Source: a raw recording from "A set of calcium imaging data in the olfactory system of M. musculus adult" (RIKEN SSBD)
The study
In vivo two-photon GCaMP imaging of the adult mouse olfactory system (sensory neuron cell bodies, their axon terminals in glomeruli, mitral/tufted dendrites and cell bodies), comparing activity during different nasal airflows and during odors at several dilutions.

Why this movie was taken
It is one recording of that collection, the periodic-airflow trial with benzaldehyde 1:100000; a continuous-airflow counterpart exists. Cells are mitral/tufted, probably dendrites in glomeruli (inferred); GCaMP variant and genotype are not recorded. Odor, dilution and airflow (one artificial sniff per 0.6 s) are inferred, the airflow partly from the signals. Both panels show the same 509 x 24 µm strip, 0.66 µm per pixel, enlarged 3x. Top: gray fluorescence, lightly smoothed. Bottom: dF/F against the mean of 41-46 s, 4 µm blur: black no change, red +30%, yellow +80%, white +150% or more, blue -25%, cyan -50%. 188 frames, 0.106 s apart, each the mean of 3 scans, cover 41.0-60.8 s of a 315 s recording. Odor onset near 48 s (first of six) is inferred; its end is not given. No motion or bleaching correction; detector offset not subtracted. No structure is labelled.

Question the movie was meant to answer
Does fluorescence change along the strip with the airflow or around the presumed odor time, and if so where, when and in which direction?

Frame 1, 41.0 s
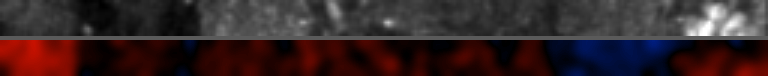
Mitral and tufted cells, the output neurons of the olfactory bulb, are probably being imaged where their dendritic tufts fill glomeruli. Each glomerulus collects axons from sensory neurons that express one odorant receptor. Those axons release glutamate onto the tufts, periglomerular and short-axon cells shape the response, and calcium entering the depolarised dendrites brightens GCaMP. Sensory neurons are known to respond to airflow pressure as well as odor (PMC8007577), so each artificial sniff, about every 0.6 s, could drive a calcium rise without any odor. The experiment asks how that rhythm interacts with dilute benzaldehyde, expected near 48 s.

No odor should be present yet, but calcium is already uneven along the strip. The end domain beyond the dim gap is roughly 20% above its own 41–46 s mean, while the long middle stretch and the brightest cluster at the opposite end are only about 5% up. Beside that cluster, a domain about 80 µm wide sits about 5% below its mean. Because neighbouring dendrites share a sign within each domain, these blocks are probably separate glomeruli caught at different phases of the sniff cycle. One frame cannot exclude slow drift or tissue motion. The cluster's high resting fluorescence may reflect more GCaMP, dense processes or cell bodies, not necessarily more activity.

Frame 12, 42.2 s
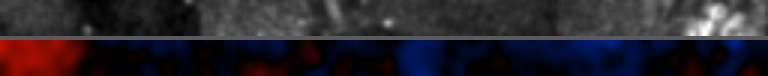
Calcium in the dendritic tufts is cycling with the presumed sniff rhythm, before any odor is expected. The end domain is high at 41.0, 41.6 and 42.2 s and low at 41.4 and 42.0 s, a period of about 0.6 s. Nearly the whole strip falls together in those troughs, by about a fifth in the bright domain beyond the gap. The same strip shows no such cycle in the trial with continuous airflow, so pulsed airflow is the likely drive, rather than an intrinsic rhythm or heartbeat.

Domains keep different phases. At 41.5 s the end domain is already about 10% up while the one beside the bright cluster is still about 10% low, and the latter peaks one frame after the end domain. The same order at 41.0–41.2 s supports the phase reading and weakens slow drift; a common brightness fluctuation would not produce opposite signs.

Airflow-sensitive sensory input probably drives each rise. Differences in input latency or periglomerular inhibition could set the lags; in other work, mitral and tufted cells differ in latency to inhaled air (PMC6597857).

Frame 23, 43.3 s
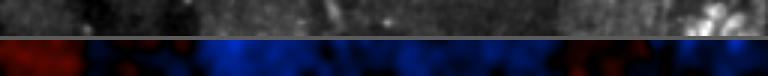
The tufts keep cycling with the presumed sniff, and the domains fire in sequence. The end domain is high at 42.2 s while the bright domain beyond the gap is near its mean. By 42.4 s the end domain has fallen back to its mean while the bright domain and long middle stretch are still about 15% up. All are high at 42.9 s, and at 43.3 s the end domain is up again while the bright domain is still low. The end domain thus leads by roughly 0.1 s, probably through earlier sensory drive or weaker inhibitory delay.

The domain beside the bright cluster is already slightly above its mean at 43.3 s, though it was slightly low at 42.2 s, so its lag is not fixed.

Most of the strip drops from above to below its mean between 42.4 and 42.6 s, so dendritic calcium is cleared quickly and the indicator follows it. Breathing-locked movement is a poor explanation, because such swings are missing when airflow is continuous and the bright processes hold their place here. No odor-like sustained change appears.

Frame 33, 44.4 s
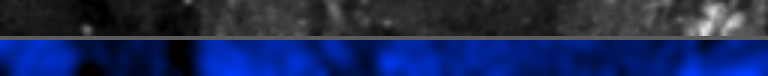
The tufts complete two more sniff-length cycles, and at 44.4 s nearly the whole strip is in the trough between them. The bright domain beyond the gap swings from about 10% below its mean at 43.3 s to nearly 20% above it at 43.4–43.5 s. It is about 20% low by 43.9 s, high at 44.1–44.2 s and low now, still about 0.6 s per cycle.

The end domain again turns first, falling below its mean at 43.6 s and fading at 44.2 s while the bright domain is still raised. This repeat supports a genuine lead, probably from earlier sensory drive. The domain beside the bright cluster falls last in the first cycle but rises only weakly in the second, so its drive or inhibition probably varies between sniffs.

A small spot in the gap holds fairly steady, which argues against uniform dimming of the whole strip. No sustained rise appears.

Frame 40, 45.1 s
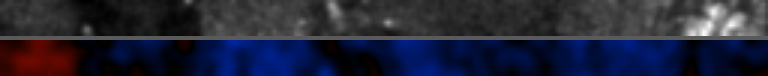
The tufts run through one more sniff-length cycle and begin the next, and again each domain turns at its own time. From the shared trough at 44.4 s, the end domain recovers to its mean by 44.5 s while the rest stays low, then reaches roughly 20% above it at 44.6 s. The bright domain beyond the gap peaks one frame later, about 20% up, when the end domain has already lost about half its rise. All are low by 45.0 s, and at 45.1 s the end domain is rising alone. The lead of about 0.1 s therefore repeats, probably set by earlier sensory drive.

The bright cluster does not form a separate late group: it peaks together with the bright domain at 44.7 s, so its processes probably share a similar input timing.

A small bright spot in the long middle stretch swings more than its surroundings, to about 25% below its mean when they are about 15% low. It could be a single strongly driven process. No sustained rise appears.

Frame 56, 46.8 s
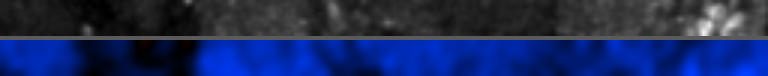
The tufts go through about three more sniff-length cycles, and the size of each domain's swing changes from one to the next. At 45.4 s the domain beside the bright cluster is about 15% up while the bright domain beyond the gap, which peaked about 0.1 s earlier, has fallen to its mean. At 45.9 s the bright domain is about 20% up, and at 46.5 s it is the strongest, roughly 25% above its mean. Sensory drive and periglomerular inhibition may favour different glomeruli on successive sniffs; the domain beside the cluster also fluctuates by about 5% in the trial with continuous airflow, so some of its variation is probably independent of the sniff.

The bright domain's swing stops sharply at the gap, as expected if its tufts act as one glomerulus. The end domain is near its mean at 46.3 s while the rest are low, consistent with its lead.

By 46.8 s nearly the whole strip is in a trough, with the bright domain about 20% below its mean. No sustained rise appears before the presumed odor.

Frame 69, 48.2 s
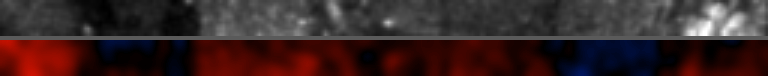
The tufts are still following the presumed sniff, and nothing yet sets the expected odor time apart. From the shared trough at 46.8 s, nearly every domain is raised at 47.0 s, the bright domain beyond the gap by about a fifth. By 47.2 s the end domain is already below its mean while the others hover near theirs. It leads again on the next cycle, up at 47.6 s and back near its mean by 47.8 s, when the bright domain and long middle stretch are raised.

The domain beside the bright cluster is about 12% low at 47.6 s and still slightly low at 48.2 s while the end domain is high, as at 41.5 s, and between those times it barely passes its mean. Its lag is therefore recurrent, though not fixed, and its drive on this sniff was weak; later sensory drive or stronger early inhibition could explain both.

The whole strip drops by 48.0 s, as in every earlier cycle. The rise at 48.2 s stays within the earlier range. If odor has just arrived, transport and receptor transduction could still be delaying its effect.

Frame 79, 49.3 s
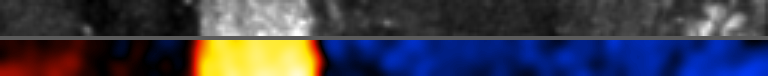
The tufts of one glomerulus now respond far beyond the sniff rhythm, and this is probably the first benzaldehyde response. The bright domain beyond the gap, about 80 µm wide, goes from slightly below its mean at 49.1 s to about 90% above it one frame later, at 49.3 s, against earlier peaks of about 25%. The rise fills the domain and stops at its borders, as expected if tufts sharing one receptor's input are driven together. The middle stretch, late domain and cluster stay in their trough, so axial movement is a poor explanation.

The two preceding cycles stayed ordinary, which fits delayed odor arrival or a presumed onset slightly too early. The same domain responds at about 48.8 s in the continuous-airflow trial; here the odor may have had to wait for the next sniff. At 48.7 s the end domain was up while this one was low; at 49.3 s, in the same phase, this one is already strongly active and no longer behind the end domain. Stronger sensory drive probably brings its tufts to threshold earlier in the sniff.

Other domains except the end one are about 10–15% low, no deeper than earlier troughs, so lateral inhibition is not shown. Whether the response persists remains open.

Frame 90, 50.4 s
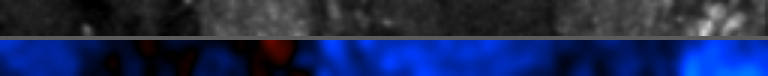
The presumed benzaldehyde response now recruits a second glomerulus and stays locked to the sniff. The bright domain beyond the gap peaks at about 110% at 49.4 s. The domain beside the bright cluster, about 15% low at 49.3 s, reaches roughly 80% at 49.5–49.6 s across its whole width. It thus follows by about 0.2 s, as it also does with continuous airflow, so slower sensory drive or early inhibition probably delays it more for odor than for air alone.

The bright domain falls to about 10% by 49.8 s, then returns to about 100% at 50.0 s, whereas the late one reaches only about 40%. Receptor adaptation or periglomerular inhibition could weaken it. The end domain is also recruited weakly, peaking near 30% on both sniffs against its usual 20%; it responds with continuous airflow too.

By 50.4 s both strong responders are near or slightly below their means, so neither holds a tonic response. The long middle stretch and the cluster nearly lose their usual 10% peaks on both sniffs, and the cluster falls about 25% low at 49.8 and 50.4 s, deeper than before. Lateral inhibition of their airflow-driven input is possible but unproven.

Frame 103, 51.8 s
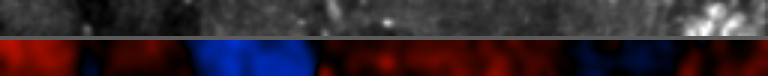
The glomerulus that responded most strongly has swung into suppression. The bright domain beyond the gap goes from near its mean at 50.4 s to about 20% below at 50.6 s, then stays roughly 25–40% low through 51.6 s while its neighbours rise and fall with the sniff. The deficit fills the domain and stops at its borders, so movement or strip-wide dimming explains it poorly. A shallow modulation of about 15% persists, against about 40% before odor, and the rise to roughly 15% below the mean at 51.8 s may be the start of recovery or just one sniff.

Its tufts have probably lost much of their sniff-driven excitation: adapted sensory neurons, presynaptic inhibition of their terminals, or periglomerular inhibition recruited by the strong response could each do this. With continuous airflow the same domain falls only about 15% after an even larger response, which fits loss of sniff drive as part of the deficit here. In other work, suppression of these cells usually mirrors reduced glutamate input (PMC8059884). Whether odor is still present is unknown.

The late responder beside the bright cluster stays near its mean, cycling weakly, so suppression does not follow every response. The cluster and long middle stretch have their ordinary peaks back by 50.6 s, so their dip lasted only as long as the response itself.

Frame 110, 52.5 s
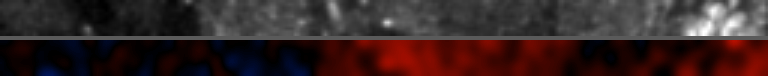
The most suppressed glomerulus is regaining its sniff-driven calcium, though recovery is incomplete. The rise in the bright domain beyond the gap at 51.8 s was just one sniff: its tufts hold about 10–20% below their mean until 52.0 s, then fall roughly 35% below at 52.2 s. The next sniff lifts them almost to their mean by 52.4–52.5 s, so this peak is higher than the last, while the long middle stretch peaks at the same level, about 12% up, both times. Recovery of this glomerulus's own drive therefore explains the change better than a strip-wide fluctuation, probably through fading inhibition or recovery of adapted sensory input.

At the shared trough this domain is still lower than its neighbours, which are about 15–20% down, so some inhibition or lost excitation probably remains. The end domain rises first again, at 52.3 s. The late responder stays close to its mean outside the trough, and no glomerulus shows a new odor-sized response.

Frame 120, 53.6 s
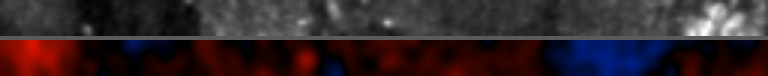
The glomerulus that responded most strongly has its sniff-driven calcium back near its mean at the peaks, but it still falls too low between them. The tufts in the bright domain beyond the gap fall about 30% below their mean at 52.9 s, slightly exceed it at 53.1 s, drop roughly 25% below by 53.4 s and are slightly above it at 53.6 s. Their swing of about 30% approaches the 40% seen before odor but sits lower, since the earlier troughs were about 20% deep and the earlier peaks about 20% up. Sensory drive has probably partly recovered, while lingering inhibition, or less residual calcium after weaker peaks, lowers the level between sniffs.

The pre-odor sequence is also back. The end domain begins recovering at 52.9 s, ahead of the bright domain, and is about 20% up at 53.6 s, while the late responder, slowest to fall at 53.3 s, is still about 10% low. The odor response therefore did not lastingly change these lags. No new odor-sized response appears.

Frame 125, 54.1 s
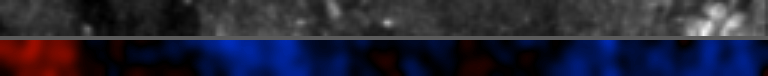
The tufts run through one complete sniff cycle, with glomeruli peaking in turn. The end domain is about 20% up at 53.6 s; the bright domain beyond the gap and the long middle stretch peak together at 53.7 s, about 10% up. The late responder beside the bright cluster peaks at 53.8 s, roughly 15% up, when the end domain is already low. Because the long middle stretch shares the bright domain's timing and phases change at borders, separate input latencies and local inhibition probably explain this better than a wave spreading through tissue.

The bright domain's peak is now clearly above its mean, so its sniff-driven excitation has recovered further, though it is still only about half its usual size. Its trough at 54.0 s is about 25% low, slightly deeper than before odor, so some inhibition may linger.

A small bright spot in the middle stretch dims with that strip-wide trough and returns at 54.1 s. The end domain then rises alone, starting the next cycle. No new odor-sized response appears.

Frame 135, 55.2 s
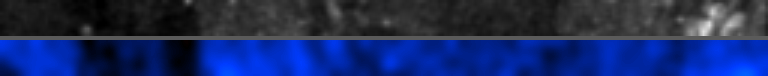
The glomerulus that responded most strongly is now back within its pre-odor sniff range at both ends of the cycle. The tufts in the bright domain beyond the gap peak about 10–15% above their mean at 54.3 s, fall roughly 20% below by 54.7 s, and reach about 20% above at 54.9 s, their highest peak since the suppression. By 55.2 s they are again only about 20% low, against 25–35% in the troughs from 52.2 to 54.0 s. Peaks and troughs have therefore both recovered, so the lingering inhibition I suggested has probably faded; successive sniffs vary, so this could still slip.

The sequence holds. The end domain is back near its mean by 54.3 s and is less depressed than the bright domain at 54.7 s. The late responder is raised alone at 54.4 s, and at 54.9 s it is still slightly low.

The gap barely changes in the 55.2 s trough, probably because it holds few tufts, although unsubtracted detector offset would also flatten it. No new odor-sized response appears.

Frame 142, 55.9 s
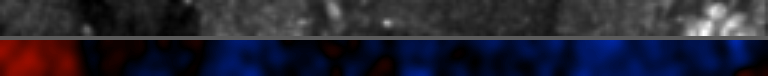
The tufts complete another sniff cycle and begin the next, and the most responsive glomerulus keeps its recovered rhythm. From the shared trough at 55.2 s, the end domain is already above its mean at 55.3 s while the rest stay low. The bright domain beyond the gap follows, about 10% up at 55.4 s and about 15% at 55.5 s, then falls to roughly 20–25% below its mean by 55.8 s. That peak is only slightly smaller than the one at 54.9 s, and the trough is about as deep as at 55.2 s, so renewed suppression is unlikely.

The late responder rises with the other tufts at 55.4 s, reaches about 20% at 55.5 s, its strongest ordinary sniff so far, and is still about 10% up at 55.6 s, when the end domain is already below its mean. Its lag here lies mostly in its fall, so its sensory drive probably lasts longer, or inhibition ends it later. Strip-wide movement would not produce these opposite signs.

At 55.9 s the end domain leads again, roughly 15% up. No new odor-sized response appears.

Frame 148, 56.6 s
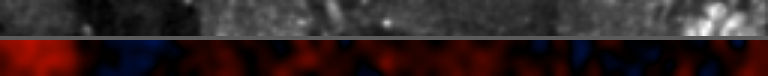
The tufts complete one more ordinary sniff cycle, and the recovered glomerulus gives another ordinary peak. The bright domain beyond the gap jumps from slightly low at 55.9 s to about 15% up at 56.0 s, holds that level at 56.1 s, and is about 20% low by 56.4–56.5 s. This matches the peak at 55.5 s, so its drive is steady within the sniff-to-sniff variation and shows no renewed suppression.

The end domain is already back at its mean at 56.1 s. Between 56.3 and 56.5 s it recovers most of its deficit while the bright domain stays low, a divergence that strip-wide movement would not explain; earlier sensory drive probably does. The late responder is only about 5% up at 56.0 s and slightly higher at 56.1 s, but then falls with the others. Its lag here lies in its rise, so longer-lasting drive is not a fixed property.

The small bright spot fades with the strip-wide trough. At 56.6 s the end domain leads again, with no new odor-sized response.

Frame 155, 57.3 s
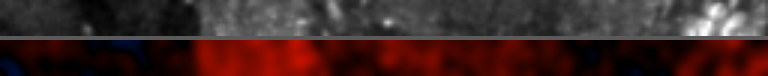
The tufts complete another sniff cycle and begin the next, with the recovered glomerulus now as active between sniffs as before odor. The bright domain beyond the gap peaks about 20% up at 56.7 s, falls about 20% below its mean at 57.0 s, and is again nearly 20% up at 57.3 s. That trough has its pre-odor depth and gives no sign of lingering inhibition, though sniffs vary.

The end domain turns first throughout: it is already falling at 56.7 s, is the lower of the two at 56.9 s, and is slightly above its mean at 57.1 s while the rest are low. By 57.3 s it is back near its mean while the bright domain is still up, again pointing to earlier sensory drive rather than strip-wide movement.

The late responder beside the bright cluster rises about 10% at 56.7 s, but at 57.2 s is still about 5% low while its neighbours are up. Its drive probably arrives late or weakly on this second sniff and varies between sniffs. No new odor-sized response appears.

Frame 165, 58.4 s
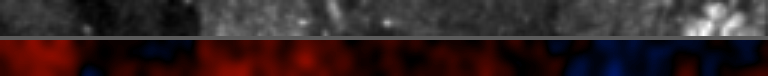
The tufts run through two more sniff-length cycles, and the glomerulus that answered benzaldehyde most strongly keeps its recovered rhythm. The bright domain beyond the gap falls roughly 20% below its mean at 57.6 s, climbs to about 20% above it at 57.8 s, is nearly as low again by 58.2 s and about 10% up and rising at 58.4 s. Troughs of this ordinary depth, followed by so regular a peak, do not suggest renewed suppression.

The end domain still turns first. It is already beginning to recover at 57.6 s while the bright domain deepens, and is the lower of the two at 58.0 s, so earlier sensory drive remains the likely cause.

The late responder beside the bright cluster only reaches its mean at 57.8–57.9 s and is still slightly low at 58.4 s while the others rise. Its drive is therefore weak on the first of these sniffs and late or weak on the second. No new odor-sized response appears.

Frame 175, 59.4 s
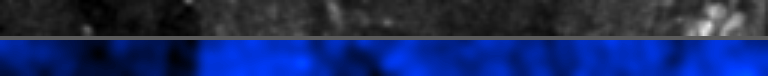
The tufts complete one sniff cycle and most of another, and the late responder beside the bright cluster shows its lag clearly again. It is slightly low at 58.4 s, roughly 10% up at 58.6 s when the end domain has already fallen below its mean, and still near its mean at 58.7 s while the rest are low. Its input was therefore late rather than weak on this sniff. On the next it peaks with the bright domain beyond the gap at 59.1 s, so the lag still varies.

The bright domain reaches about 20% up at 59.1 s, an ordinary peak. The end domain leads once more, already above its mean at 58.9 s while the bright domain is about 13% low.

By 59.4 s nearly the whole strip is in a trough, the bright domain and the cluster both about 20% low. With no odor-sized response preceding it, the cluster still falls nearly as far as at 50.4 s, so the depth of that dip alone says little about lateral inhibition; what set it apart was the loss of the cluster's peaks on the two odor sniffs.

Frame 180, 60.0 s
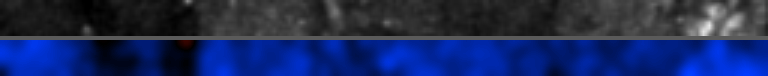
The tufts complete one full sniff cycle, and the three best-separated glomeruli turn on and off in their usual order. From the shared trough at 59.4 s, the end domain is already about 15% up at 59.5 s, while the bright domain beyond the gap has only reached its mean and the late responder beside the cluster is still roughly 10% low. The bright domain peaks at 59.6 s, about 20–25% up, and the late responder rises modestly only at 59.7 s, when the end domain is back at its mean. The end domain then falls below its mean first, at 59.8 s. Staggered sensory drive, probably shaped by local inhibition, explains this better than strip-wide movement.

The bright domain's peak and its roughly 15–20% trough at 60.0 s lie within the pre-odor range, so its recovery holds about ten seconds after its presumed benzaldehyde response. The small bright spot brightens before its surroundings at 59.5 s and fades by 60.0 s; early drive of a single process could cause this. No new odor-sized response appears.

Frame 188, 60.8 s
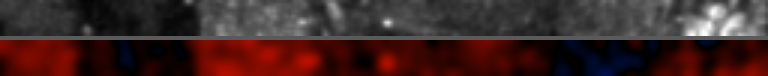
The tufts complete one more ordinary sniff cycle and begin another, so the recording ends with sniff-driven calcium intact. The end domain recovers to near its mean by 60.0 s while the bright domain beyond the gap is still about 20% low. The bright domain then peaks about 25% up at 60.3 s, among its strongest ordinary sniffs, while the end domain reaches an ordinary 15%, so the strength of drive may vary separately between glomeruli. The end domain also falls first, at 60.4 s, and rises alone at 60.7 s.

The late responder stays near its mean at 60.5 s while the others are low, then is slightly low at 60.8 s as they rise. Its lag thus appears in both fall and rise, probably from slower drive or local inhibition.

Across the movie, glomeruli cycle with the presumed sniff in staggered phases. Two respond strongly and the end domain weakly near 49–50 s, probably to benzaldehyde, and only the strongest becomes clearly suppressed before recovering. The same three domains respond in the continuous-airflow trial, but a single trial of each kind cannot prove odor as the cause.

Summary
Mitral and tufted cells, probably imaged at their dendritic tufts, receive glutamate from sensory neurons sorted by receptor into glomeruli. Local interneurons shape this input, and GCaMP reports the resulting dendritic calcium. From 41.0 to about 49 s, tuft calcium cycled every 0.60 s, by about ±20%, matching the presumed artificial sniff; the same strip shows no such cycle in the continuous-airflow trial. Domains that are probably separate glomeruli took turns: the end domain rose and fell first, the bright domain beyond the gap followed about 0.1 s later, and the domain beside the bright cluster was often last, by a variable margin. At 49.3–49.4 s the bright domain rose roughly 90–110%, and at 49.5 s the late domain rose about 80%. Both fell back and responded again near 50.0 s, the late one more weakly, and had returned to about their means or slightly below by 50.4 s. The end domain's peaks also grew, to nearly 30%, while the middle stretch and cluster almost lost theirs. The bright domain then stayed about 20–40% low through 51.6 s, perhaps from adapted input or inhibition. Its sniff peaks returned from 52.4 to 54.9 s and its troughs by about 54.6 s. Ordinary cycling continued to 60.8 s.

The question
Yes for where, when and in which direction; the cause is only partly settled. Fluorescence clearly changes along the strip at the presumed sniff period, in both directions: shared troughs (46.8 s), and opposite signs in different domains (41.0, 60.8 s). Around the presumed odor, two domains increase strongly (49.3, 49.5 and 50.0 s) and the end domain modestly, the middle stretch and cluster rise less than usual, and the bright domain then decreases (50.6–51.6 s, with deep troughs to about 54 s) before recovering. With continuous airflow the cycle is missing, but the same three domains respond at about 48.8 s, which supports pulsed airflow as the cause of the cycle and odor as the cause of the responses. Airflow and odor were not recorded independently, and there is one trial of each kind without a blank, so neither is proven. Movement explains the staggered phases, the domain borders and the missing cycle under continuous airflow poorly, though movement driven by the air pulses themselves is not excluded.

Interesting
1. Glomeruli keep a recurrent order within the sniff, before and after the response. Sensory input may differ in mechanical sensitivity or latency, with local inhibition adding delay. I am fairly sure of the end domain's lead (about 75 ms on average), less of the late domain's variable lag, since that domain also fluctuates under continuous airflow, and unsure of the cause. Test: faster imaging with recorded airflow, imaging sensory terminals, and blocking GABA receptors.

2. Both strongly responding glomeruli were excited, but only the bright domain was clearly suppressed afterwards. Under continuous airflow it responded more strongly (about 145%) yet fell only about 15%, so response strength alone does not set the depth; loss of sniff-driven input to that glomerulus probably contributes. In other work, such suppression usually mirrors reduced glutamate input (PMC8059884). I am confident of the difference in these trials, not of the mechanism. Test: repeat trials across dilutions, imaging terminals and tufts together.

3. On the odor sniffs at 49.3 and 49.9 s the bright domain was already active in a phase where it is normally still low, so it no longer trailed the end domain. Stronger input may bring tufts to threshold sooner, so timing could carry concentration. Confidence is low, since this rests on two sniffs. Test: measure response phase over many sniffs and dilutions, with axial motion correction.

